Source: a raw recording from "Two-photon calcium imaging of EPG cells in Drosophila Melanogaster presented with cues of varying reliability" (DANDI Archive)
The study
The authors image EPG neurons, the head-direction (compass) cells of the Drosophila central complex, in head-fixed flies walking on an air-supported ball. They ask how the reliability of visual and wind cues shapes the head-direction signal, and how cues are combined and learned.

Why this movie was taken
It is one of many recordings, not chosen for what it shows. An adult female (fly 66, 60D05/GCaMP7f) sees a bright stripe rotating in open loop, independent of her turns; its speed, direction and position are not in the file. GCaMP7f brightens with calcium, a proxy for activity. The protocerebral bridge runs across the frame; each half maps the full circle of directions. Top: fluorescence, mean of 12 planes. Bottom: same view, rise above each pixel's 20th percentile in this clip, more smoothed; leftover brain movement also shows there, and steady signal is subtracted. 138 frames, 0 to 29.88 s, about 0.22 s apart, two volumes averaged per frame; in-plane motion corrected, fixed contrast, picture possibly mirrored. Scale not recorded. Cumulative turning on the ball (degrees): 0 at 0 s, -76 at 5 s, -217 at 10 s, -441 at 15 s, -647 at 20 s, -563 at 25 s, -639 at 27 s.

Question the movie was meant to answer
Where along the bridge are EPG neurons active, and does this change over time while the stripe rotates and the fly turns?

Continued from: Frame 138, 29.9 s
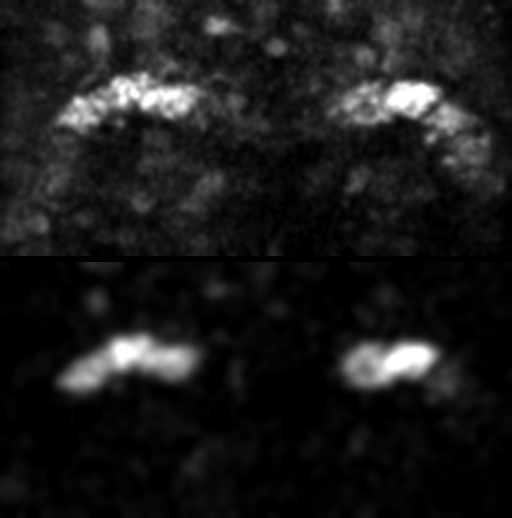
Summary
EPG neurons represent heading as a bump of activity on a ring, copied into each half of the bridge. From other work, recurrent excitation and broad inhibition keep the bump compact, while self-motion and visual inputs move it. In this movie both halves stayed active and their copies generally moved together. The bump wandered and reversed until about 5 s, then alternated mainly between two regions. One, in the outer left arm and the right inner-to-shoulder glomeruli, was occupied near 7.0, 10.5, 14.6 and 18.3 s, through most of 20 to 26 s, and nearly reached again at 29.9 s. The other, near the left midline and in the outer right, was occupied near 5.5, 8.3, 17.4 and 28.6 s. Some moves were stepwise (18.5 to 19.2 s, 29.0 to 29.9 s); others were abrupt (14.0 s, 28.4 to 28.6 s). Activity broadened and its peak weakened near 2.4, 11 to 14, 15.9 to 17.0 and 28.4 s. The bridge's total fluorescence did not rise in the broad states, so activity was shared among more cells, probably because drives competed rather than because inhibition was generally released.

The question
The movie answers this clearly for location and change, but only partly for cause. EPG activity usually occupies a limited, matching stretch of each half and shifts repeatedly. At 7.0 s it lies mainly in the outer left arm and right inner-to-shoulder glomeruli; at 15.9 s it spans most of the map; at 23.8 s it is compact near the earlier site; at 29.9 s it is centred slightly nearer the left mid-arm and right shoulder. The first frame is less reliable, probably because the scan had just started. Baseline subtraction hides steady activity, notably at the right shoulder. Second-by-second turning shows that self-motion alone does not explain the bump. Some moves fit her turns in sign (0 to 1.5 s, the reversal between 18.5 and 19.8 s, 25.7 to 27 s), but the bump swung about 50 degrees each way around 3 s while she hardly turned, stayed put as she turned 60 degrees from 22 to 23 s, and moved about 135 degrees while she turned about 58 degrees around 18 s. Without stripe position, the movie cannot show whether vision, network dynamics or both supplied the rest.

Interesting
First, the bump repeatedly revisits two regions. This could reflect uneven connections that favour certain headings, or simply a repeating stripe position. In this fly's other open-loop recording the left-midline and outer-right region is again favoured, but the outer-left-arm site is rarely held and a site nearer the wrap point replaces it, so a fixed preference for both regions is unlikely. Aligning bump to stripe position, and repeating in darkness or with the stripe offset, would separate these.

Second, broad activity often has a weak peak and precedes a new compact bump (15.9 to 17.4 s, 28.4 to 28.6 s), yet travelling bumps can be broad and bright (29.4 s). Conflict and travel may be distinct network states, both under an inhibition that holds total activity nearly constant. I am moderately confident, since averaging could blend states. Faster imaging, controlled cue conflict and Delta7 silencing would test this.

Third, which copy is brighter depends on where the bump sits: the right copy is about 1.3 to 1.7 times the left when activity is in the outer right (8.3, 17.4, 28.6 s), and about 0.8 times when it is in the right inner-to-shoulder glomeruli. The other recording of this fly also has a brighter right copy when the bump is in the outer right and a brighter left copy nearer the wrap point, so uneven expression, axon number or optics is likelier than asymmetric PEN drive during turns. A calcium-independent label in the same cells would decide.

